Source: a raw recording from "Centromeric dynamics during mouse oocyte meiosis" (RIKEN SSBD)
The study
The collection is confocal time-lapses of mouse oocytes in meiosis, on SUMO, PIAS ligases (SUMO E3 ligases), Sgo2 and PP2A at centromeres, and on centromeric cohesion.

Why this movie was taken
It is one of several recordings of oocytes expressing dominant-negative PIAS tethered to kinetochores through a Rec8 fragment and CENP-C. Rec8 is a meiotic cohesin subunit that separase can cut. Here the fragment is, by its name, non-cleavable (nc); sister movies use a cleavable version. Left: fluorescence, maximum projection of 10 planes 2.6 µm apart; green is mNeonGreen on the fusion, magenta is H2B-mCherry (chromosomes). Right: transmitted light, middle plane only. 0.119 µm per pixel, 30 µm field, so only part of the oocyte may be in view. 160 frames, about 5.86 min apart, 0 to 931.2 min; 5 are missing and black. The stage at the first frame and any treatment times are not recorded. Whole-field jumps are probably re-centring. Images are smoothed, gamma 0.8, with fixed contrast per channel, so weak green may be mostly background; bleaching is uncorrected. Nobody chose this recording for what it shows; it may be uneventful.
Question the movie was meant to answer (inferred): with the non-cleavable fusion expressed, where and when is green signal seen, and how do the chromosomes behave over the recording?

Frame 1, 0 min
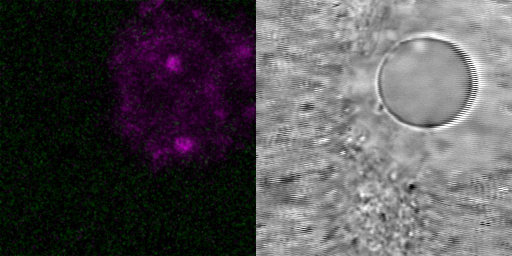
This is a mouse oocyte still arrested in prophase of meiosis I: its nucleus, the germinal vesicle, is intact, with a single smooth, round nucleolus about 11 µm across in transmitted light and granular cytoplasm beside it. H2B-mCherry forms a diffuse haze over and around the nucleolus, so the chromatin is still decondensed. Its few brighter clumps are probably chromocentres, where pericentromeric heterochromatin from several chromosomes clusters. No clear chromatin ring surrounds the nucleolus, although the projection and cropped nucleus make that hard to judge.

When arrest ends, Cdk1 activation normally breaks down the nuclear envelope, chromosomes condense into bivalents, and a spindle aligns them. Separase then cuts Rec8 on chromosome arms so homologues part, while Sgo2 and PP2A keep centromeric Rec8 dephosphorylated and uncut, holding sister chromatids together until meiosis II. The experiment asks whether SUMO ligation by PIAS at centromeres matters here, using dominant-negative PIAS tethered through CENP-C and a Rec8 fragment that separase should not remove.

The fusion shows no centromeric foci yet; mNeonGreen is only speckle, as strong over cytoplasm as over nucleus, and so probably background. The fusion may be scarce, not yet made, or below detection.

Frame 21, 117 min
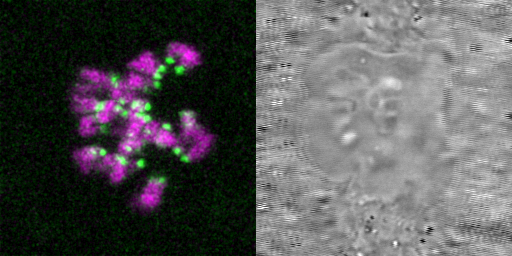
The oocyte has resumed meiosis and reached early prometaphase I. Chromatin gathers into patches while the nucleolus is still intact at 76 min; by 82 min the nucleolus is gone and the chromosomes draw together, so nuclear envelope breakdown probably falls between, driven, as in other oocytes, by Cdk1. A granule-poor zone remains around the chromosomes, so organelles have not yet filled the former nuclear space. By 117 min the chromosomes are shorter and more clustered, but not aligned.

The fusion appears as faint foci at 88 min, clear ones by 94 min, and brightens until about 111 to 117 min, many foci lying at chromosome ends, where mouse telocentric chromosomes carry their centromeres. This fits kinetochore targeting by CENP-C. Loading begins within about 10 min of breakdown but takes some 25 min to level off, so breakdown probably admitted a dilute cytoplasmic pool that then filled centromeric sites. Cdk1-enhanced centromere binding or ongoing translation could contribute.

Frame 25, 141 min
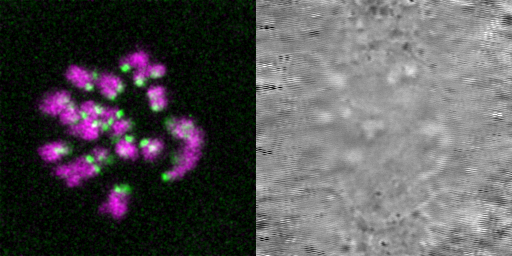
The oocyte is still in prometaphase I, and its chromosomes are resolving from a cluster into separate bivalents. Gaps open gradually between them, clearest from 129 to 141 min, while a central-left group stays crowded. Many outer bivalents carry their fusion foci on the side facing the middle, with arms pointing outward. In other mouse oocytes, microtubules first form an apolar ball, and chromosomes move over its surface (PMC12457643). Such a ball pushing arms outward while kinetochores stay inward would fit here, although the spindle is unlabelled. Continued compaction could also widen the gaps.

One curved chromosome mass lengthens to about 8 µm. It carries more than the two foci expected of a single bivalent, and about three bivalents' worth of H2B, so it is probably a chain of neighbouring bivalents rather than one pulled from both ends. No bivalent is convincingly stretched, and no plate has formed.

The fusion stays centromeric without a clear gain, so the initial loading has largely levelled off. The granule-poor zone loses its outline, perhaps as organelles mix in, though a focus shift could contribute.

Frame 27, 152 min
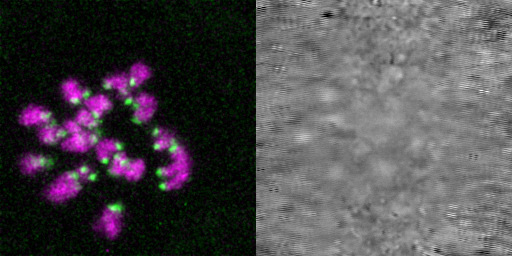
The oocyte remains in prometaphase I, and its bivalents are rearranging around a chromosome-free centre. The crowded group loosens, mostly between 146 and 152 min, as its bivalents shift outward and its foci separate, leaving a hollow with many fusion foci on its rim. In other mouse oocytes, chromosomes spread over the early microtubule ball toward its future equator and form a prometaphase belt (PMC12457643). This arrangement, with kinetochores inward and arms outward, supports that explanation better than compaction alone, but the spindle is unlabelled, and rotation of the set in projection could contribute.

Several bivalents carry two foci side by side at their inner end, probably the two homologous centromeres. They are therefore not yet visibly stretched toward opposite poles, and no plate has formed. The curved group shows a constriction but keeps its length and its many foci, so its members stay together as the crowded group opens.

The fusion stays centromeric without a clear gain.

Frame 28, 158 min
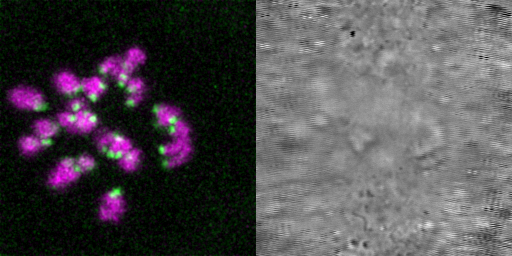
The bivalents stay in prometaphase I and keep shifting individually, with no sign of a plate. Once the drift shared by the whole set is discounted, the inner pair moves roughly 1 µm away from the crowded group beside it. This opens a chromosome-free channel, while two outer bivalents on the flank draw together, foci side by side. Such uneven moves suggest separate forces on individual bivalents, probably from microtubules or motors, rather than only rotation of a rigid set. Depth changes in the projection could mimic some of this.

Most outer bivalents still point their fusion foci inward, and the curved group keeps its foci on its inner edge. The inner pair, however, now has most of its foci on the side away from the hollow. It may sit above or below a microtubule ball, so the earlier "hollow" is better read as part of a projected three-dimensional arrangement than as a simple ring.

The fusion remains centromeric, without a clear gain, and no bivalent is convincingly stretched between poles.

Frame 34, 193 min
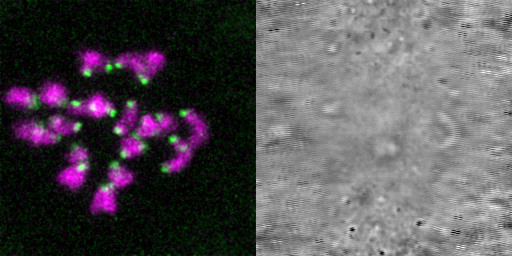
The oocyte is still in prometaphase I, and its bivalents keep turning and sorting individually, with one now oriented as if its homologous kinetochores faced opposite ways. The small bivalent that lay beneath the upper group moves inward and ends with a fusion focus at each tip, about 3.5 µm apart. A central one shows a similar layout by 193 min, although its extra focus suggests overlap with a neighbour. These axes differ, so any pulls do not yet share one spindle direction. In other mouse oocytes, early attachments are often unstable and repeatedly corrected, and rotation in depth could also have revealed these paired foci, so tension is not established.

Other bivalents also shift one by one. The inner pair comes apart by 170 min. One bivalent leaves the curved group between 176 and 187 min and joins the inner ones, confirming that this group held several bivalents. These moves partly fill the former hollow, weakening the simple inward-kinetochore ring as a description, but no plate forms.

The fusion remains at centromeres without a clear gain.

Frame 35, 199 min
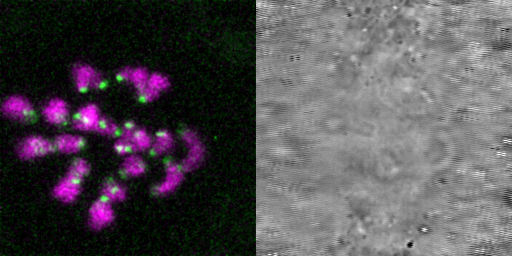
The oocyte is still in prometaphase I, with bivalents probably still being moved and reoriented by microtubules rather than held in stable bipolar attachments. Most of the displacement is shared with nearby cytoplasmic features, so it is drift.

Beyond that drift, the fusion foci at the inner end of the brightest central mass spread from about 0.6 to 2 µm apart, with chromatin between them. This mass now carries four foci in a row, strengthening the view that it is two overlapping bivalents. Its lengthening may be sliding rather than stretch. The small bivalent with tip foci does not lengthen: its tips are now roughly 3 µm apart, and a neighbour moves over it. Sustained tension is therefore still not shown, although tilt could shorten the distance.

The two upper bivalents separate by about 1 µm, but each keeps its focus spacing, so they move as units.

Some foci on the curved group dim, probably because they shifted between widely spaced planes, since the fusion stays centromeric elsewhere. No plate forms.

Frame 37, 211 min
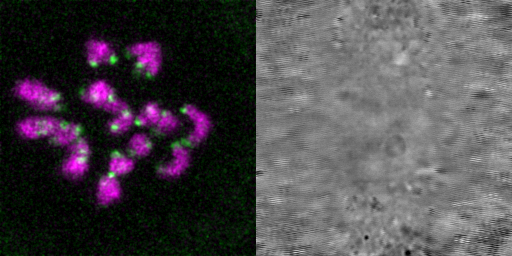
The oocyte remains in prometaphase I, with its bivalents still being sorted individually, probably by changing microtubule and motor forces. Beyond the shared drift, one left-flank bivalent moves away from the bright central mass, from about 3.5 to 6 µm over two steps, and comes to overlap its outer neighbour. Another bivalent swings against the flank group below, leaving a wider chromosome-free space between flank and centre.

In the centre, two side-by-side fusion foci part steadily, from roughly 0.9 to 1.7 to 2.8 µm. They end on separate chromatin bodies, so overlapping bivalents are probably uncoupling rather than one being stretched. One of these bodies has a focus at each tip about 2 µm apart, an orientation compatible with bipolar attachment, but it does not lengthen.

The upper curved bivalent regains its end focus, supporting the earlier plane-shift explanation over fusion loss. Its end foci stay about 4 µm apart, so it shows no progressive stretch. The fusion remains centromeric, and no plate forms.

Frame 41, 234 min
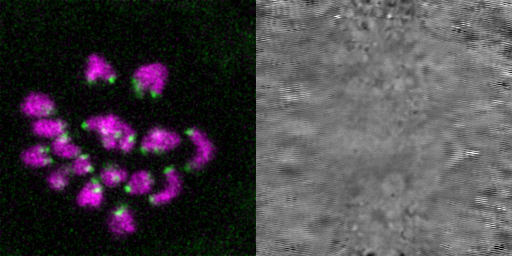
The oocyte is still in prometaphase I, and its bivalents are spreading into a looser arc. The crowded left flank resolves, mostly by 223 min, into a chain of separate bivalents curving under the central group. Most outer bivalents, including the upper pair and the lowest one, keep their fusion foci inward and arms outward. This again favours the kinetochores-inward belt known from other mouse oocytes, now around a centre that still contains bivalents.

The bright central mass moves away from the upper pair, their separation growing steadily from about 4.6 to 7.4 µm. Expansion of the unseen spindle could contribute, but the whole set lengthens much less, so local transport or tilt is more likely. Two lower bivalents approach to about 2 µm at 223 min, then part to 3.4 µm, as expected of unstable attachments.

The small central body with foci about 2 µm apart does not lengthen before merging into the central mass in projection. The curved bivalents' tips also stay about 4 µm apart, so sustained bipolar tension remains undemonstrated. The fusion stays centromeric, and no plate forms.

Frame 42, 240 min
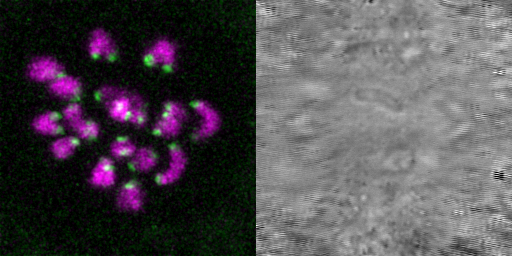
The oocyte remains in prometaphase I, with its bivalents still held in an open arc and moved in small groups, probably by microtubule and motor forces on an unlabelled spindle. The whole set jumps about 3 µm together, which is drift or re-centring. Beyond that shift, the left-flank chain opens: its lower-left bivalent parts from the next one in the chain from about 4.1 to 5.5 µm, while the two bivalents at the chain's upper end move outward together by roughly 1 µm.

The gap between the central mass and the upper pair barely changes (about 7.4 to 7.7 µm), so the earlier separation has paused. The body right of centre swings from lying sideways to upright, a sign that its attachments can still reorient. A small lower bivalent now shows fusion foci on opposite sides, about 1.6 µm apart. This suits bipolar attachment, but its spacing hardly grew, and a plane shift may have revealed the fainter focus.

The curved bivalents' tips stay near 4 µm. The fusion stays centromeric, and no plate forms.

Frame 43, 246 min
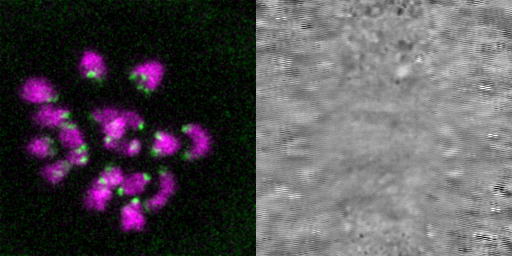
The oocyte stays in prometaphase I, and its bivalents keep turning and regrouping, as expected if kinetochore attachments are still being made and lost. The whole set moves about 2.5 µm together, which is drift or re-centring. Beyond that, the lower bivalents draw closer: the small one with opposed foci comes to overlap its brighter neighbour (centres about 3.7 to 2.8 µm apart), so its possible bipolar layout is no longer clear. The bivalent beside it now shows a fusion focus at each end, roughly 3.6 µm apart, a better bipolar candidate, although the second focus was faint before and could have shifted plane.

The central mass opens into a broad arch with separate lower bodies, supporting overlapping bivalents. The body right of centre turns again, bringing its foci to its inner side. The right curved bivalent's tips approach (3.8 to 3.1 µm), by bending or tilt, arguing against sustained stretch.

The upper-right bivalent's two foci become about four, perhaps resolved sister centromeres, but one frame cannot establish that. The fusion stays centromeric, and no plate forms.

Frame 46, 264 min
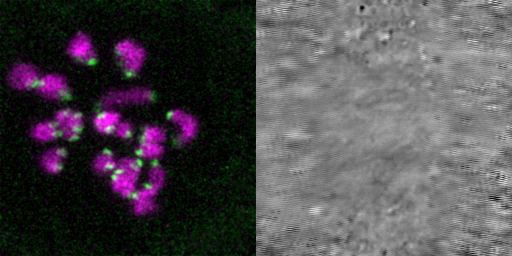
The oocyte remains in prometaphase I, but one bivalent now looks more convincingly held from both ends. The central arch separates from the bright mass beneath it by 252 min as a single long bivalent with one fusion focus at each tip. Its tips lie about 5.6 µm apart, then 6.0 and 6.6 µm, while its bend flattens by 264 min. This suits opposing pulls on homologous kinetochores while chiasmata and arm cohesion hold. However, its chromatin and foci dim in the last frame, so it may also be tilting or changing depth.

Other bivalents still reorient without a shared axis. The two upper-left ones swing from side by side to end to end, and the lower bivalents crowd together. The lower bivalent with paired end foci keeps them about 3.2 to 3.5 µm apart before overlap hides it, so it shows no progressive stretch.

The upper-right bivalent's four foci do not persist, weakening the suggestion of resolved sister centromeres. The fusion stays centromeric, and no plate forms.

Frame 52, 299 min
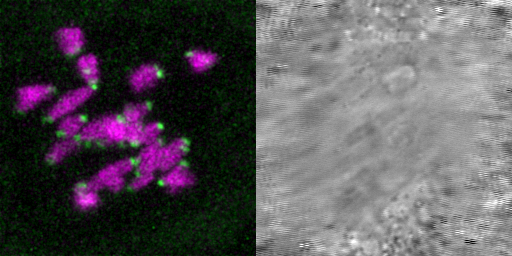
The oocyte is probably in late prometaphase I, with its bivalents gaining a common axis as the unlabelled spindle becomes bipolar. Until 275 min they mostly keep their mixed orientations. The set then reorganises quickly, and from 287 min several bivalents lie nearly parallel as long rods with fusion foci at opposite tips. One on the left stays about 6.5 to 7 µm long at 293 and 299 min, as expected if homologous kinetochores are pulled apart while chiasmata and arm cohesion hold. Faint streaks in transmitted light follow the same axis and may be spindle fibres. Rotation of the spindle into view could also contribute.

Much of the set now forms a loose band across this axis, perhaps the start of congression, but outlying bivalents remain and there is no tight plate. One, apart from the upper group by 287 min, is probably still unaligned.

The earlier long bivalent straightens at 269 min, then overlaps the central mass, so its tension cannot be followed. The fusion stays centromeric, without a clear gain.

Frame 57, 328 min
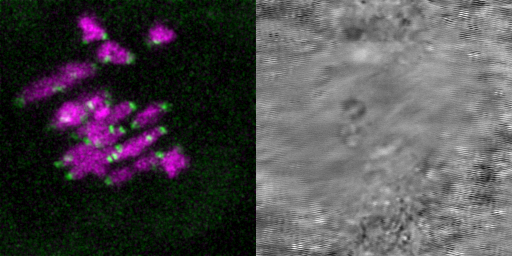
The oocyte remains in late prometaphase I, with most bivalents now lying along one spindle axis but not collected at one level. The shared orientation persists across all these frames, together with faint parallel streaks in transmitted light, supporting a bipolar spindle over a brief rotation into view. By 316 min several rods in the main group carry fusion foci at both tips, consistent with homologous kinetochores attached to opposite poles. The lower-left bivalent is drawn into this group, mostly between 310 and 316 min.

The inner upper-right bivalent shows foci at both ends along the axis at 316 min, then vanishes from its place by 322 min. It may have joined the main group by fast congression, but a depth change cannot be excluded.

On the left flank, two parallel bivalents slide end to end; the resulting rod, roughly 10 µm long, is probably their overlap, not stretch. At least three bivalents remain outside the group, and central foci stay staggered, so there is no tight plate. The fusion stays centromeric without a clear gain.

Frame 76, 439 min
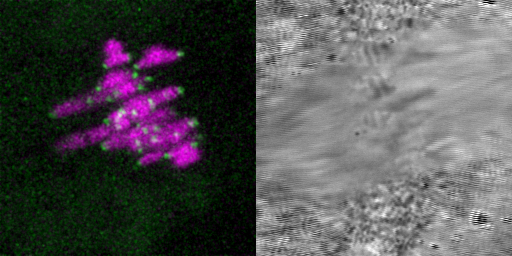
The oocyte has reached a loose metaphase I-like arrangement, with its bivalents congressing to the middle of what is very probably a bipolar spindle. The upper outliers are drawn in mostly by 346 min, and the set shortens across the spindle from about 22 to 17 µm by 439 min. Fine parallel streaks fill a granule-poor zone around the chromosomes, matching the bivalents' axis even as that axis tilts.

Many bivalents carry fusion foci at opposite, pole-facing ends. The uppermost holds two foci about 3 to 3.4 µm apart from 387 min, with its arms bulging away from the spindle. This steady spacing suits balanced pulls on homologous centromeres, resisted by chiasmata and arm cohesion.

Alignment remains imperfect: long bivalents project toward a pole in most frames, but how far, and which side, varies. They probably shift along the axis as attachments adjust, although overlap prevents tracking them individually. Homologues have not visibly segregated, so there is no sign of anaphase. The fusion persists at centromeres, but its brightest foci dim by about a fifth while H2B does not. Slow loss or bleaching of the fusion could explain this.

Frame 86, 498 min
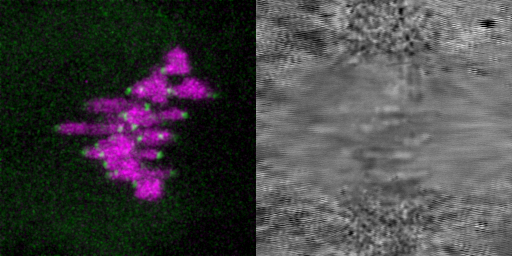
The oocyte remains in a loose metaphase I-like state: the spindle turns as a unit, but its bivalents do not tighten into a plate. The chromosome rods and transmitted-light streaks rotate together, the rods by about 20° by 486 min, supporting a connected bipolar spindle rather than separate chromosome movements.

Beyond that rotation, the two uppermost bivalents shift toward one pole, ending up about 5 µm off the group's midline from 480 min onward. Unequal pulling or unstable attachment could cause this, though spindle tilt may exaggerate it. The right one of the pair keeps its end foci roughly 4.5 to 5.5 µm apart where both are clear, which suits tension without separation.

Long rods still project toward both poles with fusion foci at their tips, while the edge bivalents bulge outward. The set stays about 16 to 18 µm across the spindle, so congression has stalled rather than progressed. Foci remain interspersed and no two sets part, so anaphase has not visibly begun. The fusion stays centromeric, without a clear gain.

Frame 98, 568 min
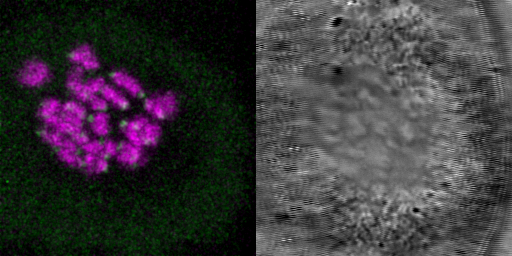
The oocyte remains in a loose metaphase I-like state, and its spindle is probably tilting as a unit until its axis points nearly along the line of view. Little changes to 510 min. The parallel rods then turn obliquely and shorten in projection, and at 556 min the bivalents appear as separate bodies spread over a roughly round area about 15 µm across. Transmitted-light streaks shorten into spots together with them, favouring rotation of a connected spindle over bivalents scattering or recoiling. By 568 min the visible rods slant the opposite way, as if the axis had swung past end-on. The cell edge also enters view, so the whole oocyte may be rolling, and spindle migration cannot be inferred.

Two upper rods at 568 min still carry fusion foci at their tips, one pair about 4 µm apart, and no two chromosome sets emerge. Anaphase has therefore not visibly begun, although end-on overlap could hide small separations. One bivalent lies outside the group, probably unaligned. The brightest foci lose about a third of their intensity between 498 and 568 min while H2B stays nearly steady. Depth, overlying chromatin, bleaching or fusion loss could each contribute.

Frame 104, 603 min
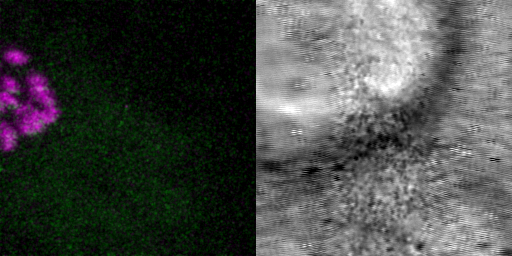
The oocyte probably enters anaphase I late in this interval, although the moment of parting falls in a missing frame and the sets are partly cropped. Until 586 min the spindle swings back from its end-on view: bivalents lengthen into slanted rods, with fusion foci at many of their pole-facing tips, and the transmitted-light streaks slant with them. The rods still form one set, with one small body apart.

By 597 min roughly 18 compact bodies form a rounded group, and several others lie apart beyond a chromosome-poor gap. The rounded group holds a little over half of the H2B signal seen at 586 min, as expected if its bodies are half-bivalents. Dark, curved boundaries appear in transmitted light and probably mark a cleavage furrow or forming polar body. In sister oocytes with these fusions, a similar boundary appears within minutes of two chromosome sets parting. This comes about 8.5 h after envelope breakdown, usual for mouse oocytes. Scattered bivalents in a rolling oocyte remain a less likely reading, and at 603 min only part of one group is in view.

The fusion is still at centromeres at 597 and 603 min, though dimmer. That fits its non-cleavable design but does not test it, since CENP-C tethering alone could keep it there and a sister oocyte with the cleavable version also keeps foci after its sets part.

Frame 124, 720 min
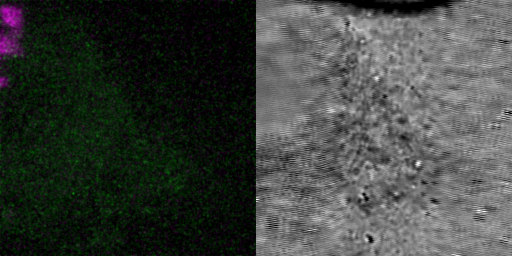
The oocyte has probably finished its first division, and one chromosome set is loosening from a compact mass into separate bodies, although most of it lies beyond the field edge. A sliver shows until 621 min and none at 633 to 638 min; a compact edge returns from 650 to 679 min. From 685 min it breaks into separate bodies, one of them curved, spread over about 14 µm by 703 min beside a granule-poor zone that is probably spindle territory. By 720 min three remain in view. The chromosomes therefore stay condensed, without sign of a re-forming nucleus.

Sister oocytes whose homologues visibly part follow the same course: each set packs tightly, then scatters and gathers on a second spindle. Prometaphase II is thus the best reading here. Loosely arranged bivalents that never segregated are not excluded, because cropping prevents counting or pairing, and the dark boundary fades by 662 min without a polar body being seen.

Fusion foci persist on the visible edge to about 679 min and as one or two faint spots at 691 to 703 min, then are lost in the haze. Gradual fusion loss, bleaching or depth could explain the fading. The haze ends obliquely and probably reports dilute fusion or autofluorescence in the cytoplasm.

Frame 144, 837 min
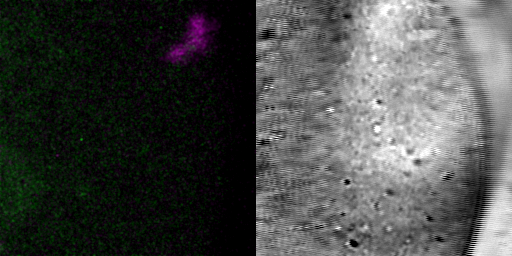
The oocyte's meiotic outcome stays out of sight, but by 837 min a compact chromatin mass lies near its surface. No chromosomes are in view from 732 to 808 min, while the field moves toward the cell margin. A small mass shows at the edge of the field at 814 min, is missing at 820 min, and is in view again from 826 min, so it was probably already at the margin, though how it got there was not seen. By 837 min it is about 8 µm long and bent, and overlaps the oocyte's edge in projection. It is much smaller than the bivalent set, dimmer in H2B, and shows no separate bivalents.

The mass could be chromosomes in a first polar body, which would fit the division inferred earlier, or a tightly packed cortical set such as a metaphase II plate seen from the side. A stray cluster or part of an unsegregated set is also possible. No clear polar body encloses it in the single transmitted-light plane, so none of these is proven.

The mass shows no fusion foci, but depth, bleaching or fusion loss could each explain that. The fusion haze fades over the outer 15 to 20 µm inside the cell edge, so this margin lies at another depth or contains less fusion than the interior.

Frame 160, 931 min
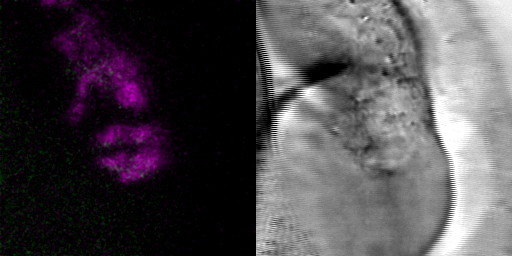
The chromatin now in view probably belongs to a first polar body that is dividing or fragmenting, with an abnormal cleavage of the oocyte itself as the main alternative. It lies in two lobes beside what looks like a larger cell; the lower lobe's edge has a radius of only about 12 to 14 µm, against 33 to 38 µm for the cell edge seen just before. An open ring of chromatin about 8 µm across occupies one lobe from 849 min, and an irregular mass with trailing arms spans the neck toward the other. A further clump beyond it becomes linked to this mass in projection by 914 min. Together they carry under half of the H2B signal of the earlier bivalent set, compatible with one homologue set, though depth, bleaching and cropping also lower it.

In a sister oocyte with the same fusion, a small cell bearing one of the separated sets furrows across its stretched chromatin while a second set lies beside it. Here a dark boundary crosses between the lobes at 867 min. By 931 min it is sharp only partway in, with granular cytoplasm beside it, so cleavage is incomplete or the focus has shifted. The ring and neck mass stay about 9 to 10 µm apart, so no anaphase movement is visible.

Fusion foci are absent and the fusion haze is almost gone from these lobes. Faint mottling over the chromatin may be residual fusion or autofluorescence.

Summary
In meiosis I, microtubules attach homologous centromeres to opposite poles while chiasmata and arm cohesion resist the pull, until separase cuts arm Rec8. This oocyte begins in prophase arrest, with an intact germinal vesicle and nucleolus. The nucleolus goes between 76 and 82 min, so nuclear envelope breakdown probably falls there; chromosomes compact, and fusion foci appear at centromeres from 88 min and level off by about 117 min. Until about 275 min bivalents sort individually on mixed axes, many with centromeres inward, as in the belt known from other mouse oocytes (PMC12457643). From 287 min they share an axis, with foci at opposite tips and parallel transmitted-light streaks, probably a bipolar spindle. They gather loosely by 439 min but form no tight plate by 498 min. The spindle then tilts. Between 586 and 597 min the set probably divides: a rounded group with a little over half the H2B lies apart from other bodies, beside a new cell boundary. One set packs, then loosens from 685 min, probably toward meiosis II, and leaves the field by 732 min. From 814 min other chromatin is found at the cell margin; by 931 min it spans two small lobes, probably a dividing or fragmenting first polar body. Homologues were never seen in the act of parting.

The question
The movie answers this partly. Fusion foci are absent at 0 min, appear at centromeres from 88 min, and persist through prometaphase (193, 246 min), loose alignment (498 min) and the probable division (597, 603 min). They dim slowly from about 400 min, are faint by 691 to 703 min and are absent at 931 min; bleaching, depth or real loss could explain this. Chromosomes condense, biorient, align imperfectly and probably segregate about 8.5 h after envelope breakdown. In three sister oocytes with the non-cleavable fusion two chromosome sets part, so this fusion does not generally block the first division. Of two with the cleavable version, one divided and one had not by 803 min. Non-cleavability cannot be judged from the foci: CENP-C alone could hold the fusion, and foci also dim but persist past division in a cleavable sister.

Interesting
1. Foci begin about 10 min after envelope breakdown and fill over some 25 min. The fusion may be kept out of the nucleus, or centromere binding may rise with Cdk1 activity. The timing is fairly sure, the cause is not. Image every minute with a nuclear-import reporter, add a nuclear localisation signal, and inhibit Cdk1.

2. Bivalents are long rods that project poleward without forming a tight plate for over 3 h (about 299 to 498 min). Similar rods appear in sisters with either Rec8 version, so cleavability is an unlikely cause. Tension may be high, arm linkage stretchable or attachment correction poor. The shape is clear, but a defect is only moderately likely without an untethered control. Compare with SUMO-ligase-active and untethered fusions, labelling the spindle, scoring cold-stable attachments and measuring centromere spacing in three dimensions.

3. At the end, chromatin spans the neck between two lobes of polar-body size (931 min). The polar body may be dividing or fragmenting around its chromosomes, as in one sister, or the oocyte may have cleaved abnormally. Confidence is moderate. Follow whole oocytes with membrane and spindle reporters, keep both chromosome sets in the field, and test whether TEV-cleavable Rec8 changes the linkage.

